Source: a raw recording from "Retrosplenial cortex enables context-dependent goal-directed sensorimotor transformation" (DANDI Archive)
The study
Thirsty head-fixed mice learn to lick for water within 1 s of a 3 ms deflection of one whisker, but only during one of two background noises, which alternate every 20 trials. Licking after a 10 ms tone is always rewarded. The authors ask how context changes the flow of cortical activity from sensation to movement.

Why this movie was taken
It is one of many recordings, not chosen for what it shows. Awake mouse PB185 has jRGECO1a (brighter means more neuronal population calcium; line inferred), imaged over left dorsal cortex through the skull. One panel shows dF/F minus each pixel's 25th percentile, from -3.2% (black) to +14.5% (white). Anterior is right, lateral up, midline along the bottom; the top right corner is outside the brain and can flicker with movement. Approximate atlas positions (x from left, y from top, %): whisker S1 (36,42), whisker S2 (34,26), whisker M1/M2 (70,81), retrosplenial (43,90). Brown noise (whisker rewarded); whisker deflection at 2.9 s, no-stimulus trials at 13.3 and 21.1 s; no lick response in any. Other movements are unlisted. There are 200 frames over 29.85 s, each averaging 15 raw frames (0.15 s), so fast spread is blurred. Pixels are 27.8 µm before 2x enlargement; single cells are unresolved. Blood-volume changes, motion and bleaching are uncorrected.

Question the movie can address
Does cortical brightness change around the whisker deflection or at other times, and where and when?

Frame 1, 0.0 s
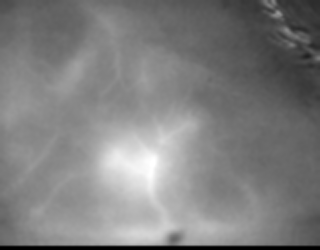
Population calcium is already high in one part of the resting cortex, about 3 s before any whisker deflection. We are looking through the skull at the left dorsal cortex, where jRGECO1a brightens as calcium enters active neurons, so each point pools many cell bodies and their processes. From other work, a deflected whisker excites brainstem and then thalamus, which drives whisker S1 and, within tens of milliseconds, S2 and whisker motor cortex. The experiment asks whether the background noise changes how that activity becomes a lick; here brown noise makes the whisker rewarded, yet the mouse will not lick.

At this moment the strongest signal, about 13% above that tissue's own low level, lies medial to whisker S1 and lateral to retrosplenial cortex, with a weaker arm reaching anterolaterally. By position this is probably limb and trunk somatosensory cortex, so an unlisted limb or postural movement could be driving it. Whisker S1, S2 and whisker motor cortex also sit about 6% above their own low levels, so the regional peak rides on a raised signal across the whole cortex, from arousal, movement or less light-absorbing blood. The brightest part follows a branching surface vessel running to the midline. Neurons cannot produce that outline, so changed haemoglobin absorption or slight brain motion probably adds to a broader neuronal signal. One frame cannot show whether this activity is rising or fading.

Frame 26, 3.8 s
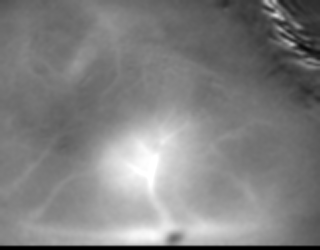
Cortical populations shift from one region to another mostly on their own schedule, during a period when the pattern outside the brain keeps changing, so the mouse is probably moving. Near 1.8 s, posterolateral cortex, probably visual and neighbouring areas, brightens by about 4% and then loses roughly half of that by 2.5 s, as the presumed forelimb and then limb and trunk areas peak. The limb peak is a smooth glow that hides the vessel and weakens by 3.1 s; such fast local change fits neuronal calcium over a slower vascular pattern. Arousal or movement could recruit these regions, but the order alone does not show one driving the other.

Just after the deflection, at 3.0 s, whisker S1 and S2 each brighten by about 1.5%, more than the cortex around them. Whisker motor and retrosplenial cortex then climb by about 2% until 3.5 s. The places and order suit a weak whisker response; in other trained mice a deflection excites whisker S1 and S2 first (PMC8285666). Yet whisker S1 rose by 2% near 1.7 s with no deflection, and the late rise is strongest along the midline, where blood or motion signals also appear, so a response is possible but not shown. By 3.8 s the limb area is bright again, while posterior cortex has dimmed by about 4%.

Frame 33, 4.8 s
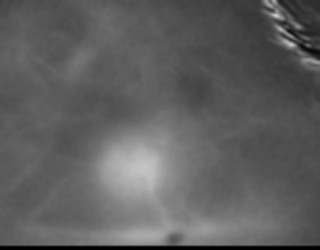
The whole dorsal cortex dims together as the probable movement subsides, and local populations fall quiet on top of that. Mean signal drops from about 6.7% to 4.0% in 1 s, with whisker S1, motor and retrosplenial cortex all falling, while the pattern outside the brain changes less. Falling arousal could lower firing everywhere; blood returning to the cortex could also darken it, since blood signals have a cortex-wide part that follows arousal in awake mice (PMC4922613). This movie cannot divide the two.

The local changes are faster. Over about 0.4 s, posterolateral cortex behind whisker S1, probably visual cortex, loses about 4% in a smooth, round patch that is deepest near 4.2 s and largely restored by 4.5 s. Blood inflow rarely reverses that fast, so a brief synchronous pause in firing is more likely; in quiet wakefulness, such pauses can be local. A second, shallower patch darkens anterior to whisker S1 by 4.7 to 4.8 s, in tongue and jaw somatosensory cortex, but nothing here shows that the first dip travelled there.

The presumed limb and trunk area declines too, with a slight recovery near 4.7 s. Its smooth posterior core outlasts the anterolateral arm, consistent with a smaller active population. Whisker S1 and whisker motor cortex only fall here, matching the absent lick.

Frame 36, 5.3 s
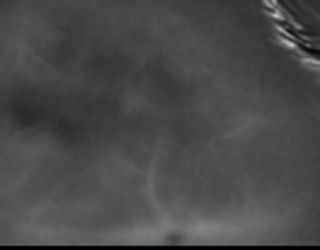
Sustained firing in the presumed limb and trunk cortex has probably stopped or dropped sharply. Its smooth core loses about 40% of its excess signal by 5.0 s and nearly all by 5.3 s. That halving every 0.15 to 0.2 s is close to the 0.11 to 0.18 s half-decay of single neurons in jRGECO1a mice (PMC6181368), so spiking must have fallen abruptly. The branching vessel remains after the glow goes, which separates a fast neuronal component from a slower vascular or motion one.

The cortex-wide fall also continues, from about 4% to 2%, and the pattern outside the brain is now nearly still, so the end of a movement with lower arousal could explain both. Brief local dips ride on it. Posteromedial cortex, near retrosplenial and medial visual areas, darkens at 5.0 s and largely recovers by 5.1 s, when a deeper dip appears in posterolateral, probably visual, cortex and then stretches anteromedially by 5.3 s. Whisker S1 and S2 have each lost about 2%, mostly as part of the general fall. Behaviour is unlisted, and 0.15 s averages cannot tell a travelling pause from separate ones.

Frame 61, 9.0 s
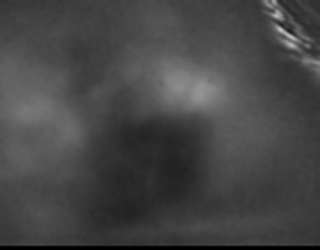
Cortical activity swings between neighbouring regions well after the whisker deflection, so spontaneous drive or unlisted movement is the likelier source. The limb and trunk populations had only paused: their glow returns by 6.3 s, just as the pattern outside the brain jumps and the mouse probably moves, then disappears by 7.2 s. Posterolateral, probably visual, cortex recovers from its pause by 5.5 s, then falls again to a deeper low near 6.0 s and stays weak and variable until 7.2 s; repeated pauses fit this better than one, with blood absorption possibly adding. It is bright by 8.4 s.

Tongue and jaw somatosensory cortex, anterior to whisker S1, fires in separate episodes: it is active at 7.1 and 7.7 s, drops out completely at 8.1 s, climbs to about 7% at 8.6 s, drops again at 8.9 s and reappears as two adjoining foci at 9.0 s. A snout or jaw movement could drive such pulses without a registered lick. Meanwhile, limb and trunk cortex dims at 7.8 s, recovers, then falls deeply between 8.4 and 9.0 s, with a steep border against the active region. That speed favours a drop in firing over blood alone. Inhibition between areas or separate inputs could produce this opposition; the images cannot distinguish them.

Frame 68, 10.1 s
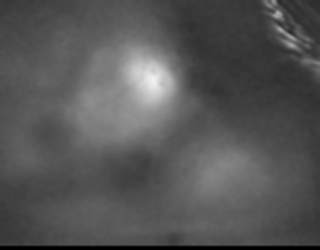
Whisker-face somatosensory and frontal motor populations now become active together, about 7 s after the deflection and with no experimental stimulus. Until 9.8 s, face cortex anterolateral to whisker S1 pulses at 9.2, 9.5 and 9.8 s, up to about 7% dF/F, while whisker S1 has its own brief rise at 9.6 s. The focus at 9.8 s is compact, probably small-whisker or snout cortex. A broader patch covers whisker S1 by 9.9 s while a faint frontal patch appears; the focus reaches about 13% and the frontal patch 6% by 10.1 s. The frontal patch is centred about 0.5 mm lateral to whisker M1/M2, midway toward the anterolateral and tongue-jaw motor areas, so it may belong to licking-related as well as whisker motor cortex.

Known excitatory S1–M1 connections could link them, and spontaneous whisking or facial movement could recruit both, but these 0.15 s averages cannot tell which leads. Internally generated activity remains possible.

Limb and trunk cortex reaches its lowest signal at 9.8 s, when visual cortex also loses a glow it had held since 8.4 s, then largely recovers by 9.9 s, which fits firing resuming after a pause. Its recovery as the face focus grows weakens the opposition I suggested earlier. Anterolateral cortex beyond the focus dims, so this is not a global brightening.

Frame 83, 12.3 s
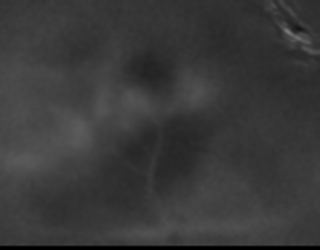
The joint whisker-face and frontal activation ends in two steps. The focus anterolateral to whisker S1 and the patch over S1 lose nearly all their excess by 10.5 s, so firing there probably dropped abruptly, while the frontal patch lateral to whisker M1/M2 dims but stays visible. The face focus then fires again, more weakly, at 10.7 s and shifts slightly posterolaterally, toward S2, by 11.1 s. Both it and the frontal patch are lost together by 11.3 s. The frontal populations therefore did not clearly outlast their partner; shared input or mutual excitation would fit this common ending.

At 11.3 s smooth dark spots already lie at and behind the original focus, and one remains to 12.3 s. This place and a delay of 1.2 to 2 s suit blood inflow absorbing light after strong activity, although local suppression of firing could add to it.

Activity moves elsewhere without a stimulus: anterolateral, probably tongue, jaw and lateral frontal, cortex and posterolateral cortex both brighten at 11.6 s. Posterolateral cortex dips sharply at 11.9 s and returns by 12.0 s, too briefly for blood. The anterior band shrinks to a small remnant by 12.3 s, as limb and trunk cortex dims. An unlisted facial movement could contribute.

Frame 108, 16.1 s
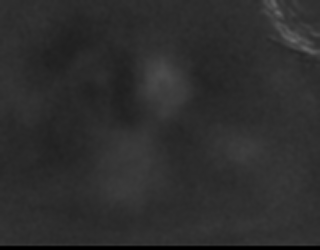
Face and whisker cortex fires up twice without a stimulus, as activity keeps alternating with limb and trunk cortex. The limb and trunk core peaks at 12.6 and 13.8 s and is weak at 13.5 s. At 14.3 to 14.6 s a broad glow covers tongue, jaw, forelimb and snout cortex, reaching about 5%, and is gone by 14.9 s. After a brief fall across most of frontal and whisker cortex at 15.3 s, a strong focus appears anterolateral to whisker S1 at 15.5 s with limb and trunk cortex dark medially. By 15.6 s it covers whisker S1 and a band runs to frontal cortex lateral to whisker M1/M2, leaving a weak patch there, nearest the anterolateral motor area, at 16.1 s. The pattern outside the brain changes at 15.8 s, just after this burst, so movement may accompany it. Recurrent sensory–motor excitation or unlisted facial movement could explain the pairing.

The no-stimulus trial at 13.3 s is a useful control. A compact focus, probably forelimb cortex, is bright at 13.5 s but was already there at 13.1 to 13.2 s, so activity at trial time need not be evoked.

The dark spot I attributed mainly to blood inflow is a focus at 13.1 s and dark again at 13.5 s, so fluctuating firing probably contributes more than I suggested.

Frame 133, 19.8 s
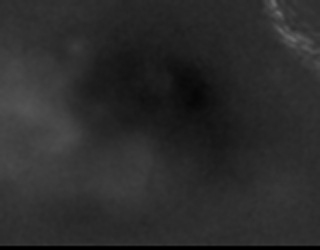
Somatosensory, frontal and visual populations take turns being active with no stimulus scheduled, so ongoing activity is larger than anything timed to the deflection. At 16.5 s posterior and medial cortex falls low, and visual cortex falls again at 16.8 and 17.1 s, while a far-lateral focus, probably auditory or temporal cortex, glows at 16.7 s. An arched band lies between whisker S1 and S2 at 17.3 s, and tongue, jaw and forelimb cortex follows at 17.4 s.

The main burst comes next. Most of the cortex drops at 17.6 s, then whisker S1, S2 and snout cortex jump together within 0.15 s, by up to about 9%, at 17.7 s. The pattern outside the brain changes from 17.7 to 18.0 s, so a whisk or body movement probably accompanies this burst, and limb, trunk and retrosplenial cortex peaks at 17.9 s as the focus fades. By 18.0 s lateral frontal cortex is dark.

A deep trough covers whisker S1 at 18.6 s and spreads to S2, snout and frontal cortex at the display floor by 18.8 s. It follows the burst by about 1 s, so blood inflow may add to reduced firing. Yet a snout focus reappears within it by 18.9 s, and two foci at 19.2 s vanish by 19.8 s, too fast for blood alone.

Visual cortex stays bright from 19.2 to 19.8 s, its sharp anterior edge probably marking an area border.

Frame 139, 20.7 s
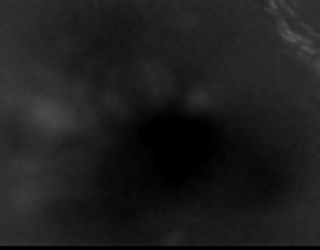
Tongue and jaw somatosensory and frontal populations fire in two brief bursts before limb cortex falls abruptly quiet, all with no stimulus scheduled. The darkest tissue at 19.8 s, anterior to whisker S1, becomes a bright focus by 20.1 s, with a band reaching toward tongue-jaw motor cortex; by position this is orofacial rather than whisker cortex. Blood would hardly clear that fast, so the dark spot was mostly a pause in firing. The activity spreads thin at 20.3 s and returns at 20.4 s as two adjoining foci, while most of whisker S1 stays dim behind a faint arc. Rhythmic jaw or tongue movement could drive such paired bursts without a registered lick, though two are too few to show a rhythm.

Visual cortex loses its long glow between 19.8 and 20.1 s and partly recovers by 20.7 s. As the bursts end, tongue-jaw and frontal cortex fades at 20.6 s, and presumed limb sensorimotor cortex drops between 20.6 and 20.7 s to the display floor, which hides its true depth. Synchronous loss of excitatory drive is likely; a small focus persists at its lateral edge, so the silence is deepest locally.

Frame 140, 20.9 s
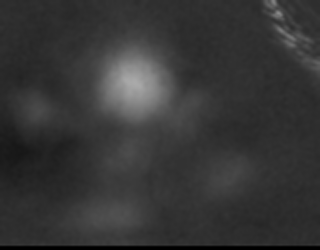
Whisker somatosensory populations fire together abruptly as the limb cortex's pause ends. Within one 0.15 s step, a round focus rises about 9% dF/F between whisker S1 and S2, slightly anterior, where there was only a faint glow. Frontal cortex gains a weak patch at the lateral edge of whisker M1/M2, and medial cortex just behind retrosplenial brightens modestly.

This pattern resembles the S1–motor response known after whisker deflection, yet it precedes the 21.1 s no-stimulus trial. The pattern outside the brain, steady just before, changes in the same frame, so the mouse probably moved, and a self-generated whisk or contact could drive the focus through thalamus. Alternatively, cortex may be rebounding from the pause, since recurrent excitation can restart many neurons together; the averages hide who leads.

Limb cortex climbs by about 4% from near the display floor, too fast for blood alone, supporting a pause in firing. Most of the cortex lifts by about 2%, so the silence I called deepest locally was wider, although motion could add to a lift this broad. Visual cortex shares little: its focus shrinks, with darker tissue medially.

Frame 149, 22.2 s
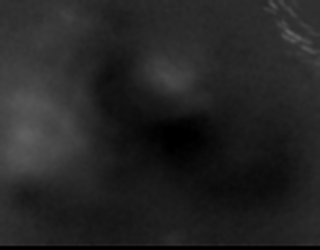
The burst in whisker cortex proves brief, and the no-stimulus trial at 21.1 s brings no burst of its own. The focus between whisker S1 and S2 loses about two-thirds of its excess by 21.0 s, while medial cortex from the limb area toward retrosplenial brightens and a band anterior to the focus dims. By 21.3 s all of these have nearly evened out. That first fall is at the fast limit of jRGECO1a decay, so a small movement artifact may add to firing stopping.

Snout-whisker populations then fire twice more, at 21.6 s and, after a lull, from 21.9 s to a peak at 22.1 s, slightly further anterior. A weak patch accompanies them in frontal cortex near the anterolateral and tongue-jaw motor areas, while whisker M1/M2 itself stays flat. Shifting facial input or neighbouring groups taking turns would fit.

Limb sensorimotor cortex darkens from 21.9 s, is already near the display floor at 22.1 s while the snout burst peaks, and reaches it by 22.2 s, now with whisker M1/M2 and whisker S1 dim. The silence therefore starts during the burst rather than after it, which suits inhibition between neighbours or opposite inputs better than rebound from the burst. Visual cortex, brightening since 21.3 s, escapes, so drive to it is probably separate.

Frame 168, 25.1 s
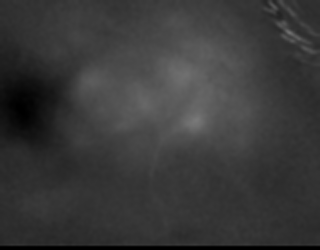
Somatosensory populations go from local snout bursts to broad joint activity, broken by a deep orofacial pause, while visual cortex has a pause of its own. The snout focus anterolateral to whisker S1 surges at 22.4 and again at 22.8 s, each time to about 7%, with a band toward lateral frontal cortex. Forelimb and limb cortex leave the display floor in between, by 22.5 s. By 23.1 s the activity has moved forward into tongue and jaw cortex, where it fades by 23.7 s.

Within the next 0.15 s, the same tongue and jaw cortex and the neighbouring frontal cortex drop to the display floor, at 23.9 s, and recover by about 24.4 s. Here the silence falls on the tissue that had just fired, so neuronal fatigue or recruited inhibition could contribute, besides lost drive.

A far-lateral focus, probably auditory or temporal cortex, is bright from 23.9 to 24.3 s, and a compact forelimb focus by 24.6 s. By 25.1 s whisker S1, snout, tongue-jaw and forelimb cortex glow together while posterolateral visual cortex falls to the floor. That drop within 0.5 s favours lost firing over blood inflow. Facial or limb movement could recruit the somatosensory areas together; the visual pause supports separate drive, though inhibition between areas remains possible.

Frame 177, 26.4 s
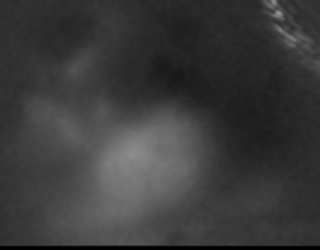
Activity passes between neighbouring populations until limb and trunk cortex fires strongly, with no stimulus scheduled. Visual cortex leaves its pause between 25.2 and 25.5 s and is moderately bright by 25.8 s. Snout cortex anterolateral to whisker S1 stays active from 25.2 to 25.4 s, then tongue-jaw, frontal and forelimb cortex brightens again around it at 25.5 s. The broad activity breaks up after that: a focus at and just anterior to tongue and jaw cortex stands out at 25.9 s and fades by 26.1 s. These may be separate populations recruited in turn rather than one travelling wave.

Snout cortex falls into a deep trough by 26.1 s, where it had been bright 0.9 s earlier. That speed suggests firing stopped, perhaps through inhibition or neuronal fatigue after strong activity, with blood inflow adding little. By 26.4 s the trough has partly filled, while limb and trunk cortex jumps about 6% dF/F within 0.3 s and hides the vessel. The pattern outside the brain, steady until 26.1 s, changes at the same time, so a body movement probably accompanies this burst and motion may contribute slightly.

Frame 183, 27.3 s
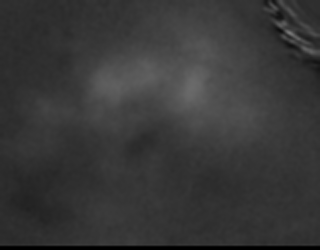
Limb and trunk populations stop firing as face-related cortex takes over, about 6 s after the last scheduled trial. Their burst peaks at 26.6 s, when a second focus, probably forelimb cortex, stands out at its anterolateral end. Both lose most of their excess by 27.0 s, fading together, which fits spiking ending and calcium being cleared.

Snout cortex, in the trough at 26.4 s, brightens from 26.7 s as its neighbours fade. By 27.2 s it has a focus within a broad lateral frontal glow, and by 27.3 s activity lies between whisker S1 and S2 and in a separate anterior, probably orofacial, focus. The overlap in time argues for groups recruited in turn rather than one sliding wave. The pattern outside the brain keeps changing to 26.9 s, so a body movement extending to the face could supply this order. Whisker M1/M2 shows little focal response.

Visual cortex, bright to 26.9 s, dips deeply at 27.2 s and refills by 27.3 s, too briefly for blood: probably a local pause.

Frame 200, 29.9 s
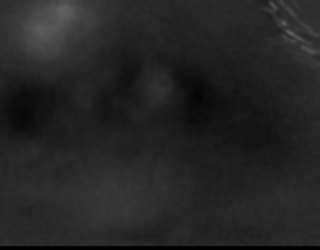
Face and forelimb populations fire briefly, then frontal cortex falls silent while the neighbouring whisker cortex stays active for a little longer. Activity that had been split between foci and then faded at 27.6 s concentrates at 27.8 s in a broad tongue-jaw and probably forelimb patch, alongside a visual focus. It is gone within 0.15 s. A focus between whisker S1 and S2 strengthens instead to 28.1 s, while posterolateral visual cortex drops to the display floor. By 28.2 s the tongue-jaw and forelimb patch and much of the cortex anterior and medial to it, including the lateral edge of whisker M1/M2, reach the floor, against a steep border with the fading whisker glow. Most refills by 28.5 s, too fast for blood. Inhibition from active neighbours, fatigue after the burst or lost drive could each explain this.

At 28.5 s medial limb and retrosplenial cortex brightens and whisker cortex dims, snout cortex reaching the floor by 28.7 s, as the pattern outside the brain changes, suggesting movement. Visual cortex falls to the floor again at 28.9 to 29.3 s and stays partly low at 29.9 s, when probable auditory cortex glows; blood may prolong this dip.

Over the whole movie, spontaneous or movement-related activity dwarfs the 1 to 1.5% rise in whisker S1 and S2 after the deflection, so one trial can neither establish nor exclude a small response.

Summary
Populations of mouse cortical neurons excite one another locally and across areas, while thalamus and arousal systems adjust their drive. jRGECO1a reports the pooled calcium, mixed here with blood and motion signals. The whole cortex starts high, with presumed limb and trunk cortex strongest, while the pattern outside the brain keeps changing; between 3.5 and 5.4 s the mean signal falls from about 8% to 2% as that pattern steadies. Such a step is too sudden for bleaching and probably mixes falling arousal after movement with blood returning. A calcium-insensitive control mouse also swings by up to 4% in 2 s, but without the small, fast, round foci seen here. Afterwards activity kept changing place. Tongue and jaw cortex pulsed from 7 to 9 s, and snout-whisker cortex joined a frontal motor patch at 10.1 s. Similar face-frontal pairings returned at 15.6 and 22.8 s, and whisker cortex burst abruptly at 17.7 and 20.9 s, each time with signs of movement. Whisker cortex fell silent at 18.8 s, limb cortex at 20.7 and 22.2 s, orofacial cortex at 23.9 s and a wide frontal area at 28.2 s; limb cortex fired strongly at 26.6 s. Visual cortex often followed its own course.

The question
Partly. Cortical brightness clearly changes at other times, in whisker S1, snout, orofacial, limb, frontal and visual cortex, most strongly at 10.1, 17.7, 20.9 and 26.6 s, none shortly after a deflection. After the deflection at 2.9 s, whisker S1 and S2 rise by about 1.5% at 3.0 s, and whisker motor and retrosplenial cortex by about 2% by 3.5 s. The places and order fit a weak response, but rises as large happen repeatedly with no deflection, the cortex was already raised, and the late part is strongest along the midline, where blood or motion may contribute. It therefore cannot be called evoked. The no-stimulus trials matter: the focus at 13.5 s was already present before that trial, and the 20.9 s burst preceded the 21.1 s trial. One deflection, averaged over 0.15 s, in one context without licks cannot show how context changes activity flow.

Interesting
1. Frontal, orofacial or limb cortex fell abruptly silent around nearby bursts (20.7, 22.2, 23.9 and 28.2 s). At 22.1 s the silence overlapped its neighbour's burst; at 23.9 s it fell on the tissue that had just fired. Recruited inhibition, fatigue, lost drive or chance could explain these. The pauses are fairly certain; the link is weak. Burst-aligned averages across many recordings, with blood and bleaching correction, and electrode recordings would test it.

2. Visual cortex often changed separately from somatosensory cortex, staying bright at 22.2 s during limb silence and pausing at 25.1 and 28.1 s during somatosensory activity, though it fell with limb cortex at 9.8 s. Separate thalamic or arousal drive is plausible; I am moderately confident of partial independence. Pupil and movement tracking, in darkness and light, could separate these sources.

3. Snout-whisker and frontal patches repeatedly appeared together and ended together at 11.3 s. The frontal patch lay lateral to whisker M1/M2, toward the anterolateral and tongue-jaw motor areas, so it may be partly licking-related. Self-generated facial movement or recurrent excitation could explain the pairing, which is fairly clear; the area is uncertain. Facial video with faster imaging and a functional map, then silencing S1 or motor cortex, could test it.

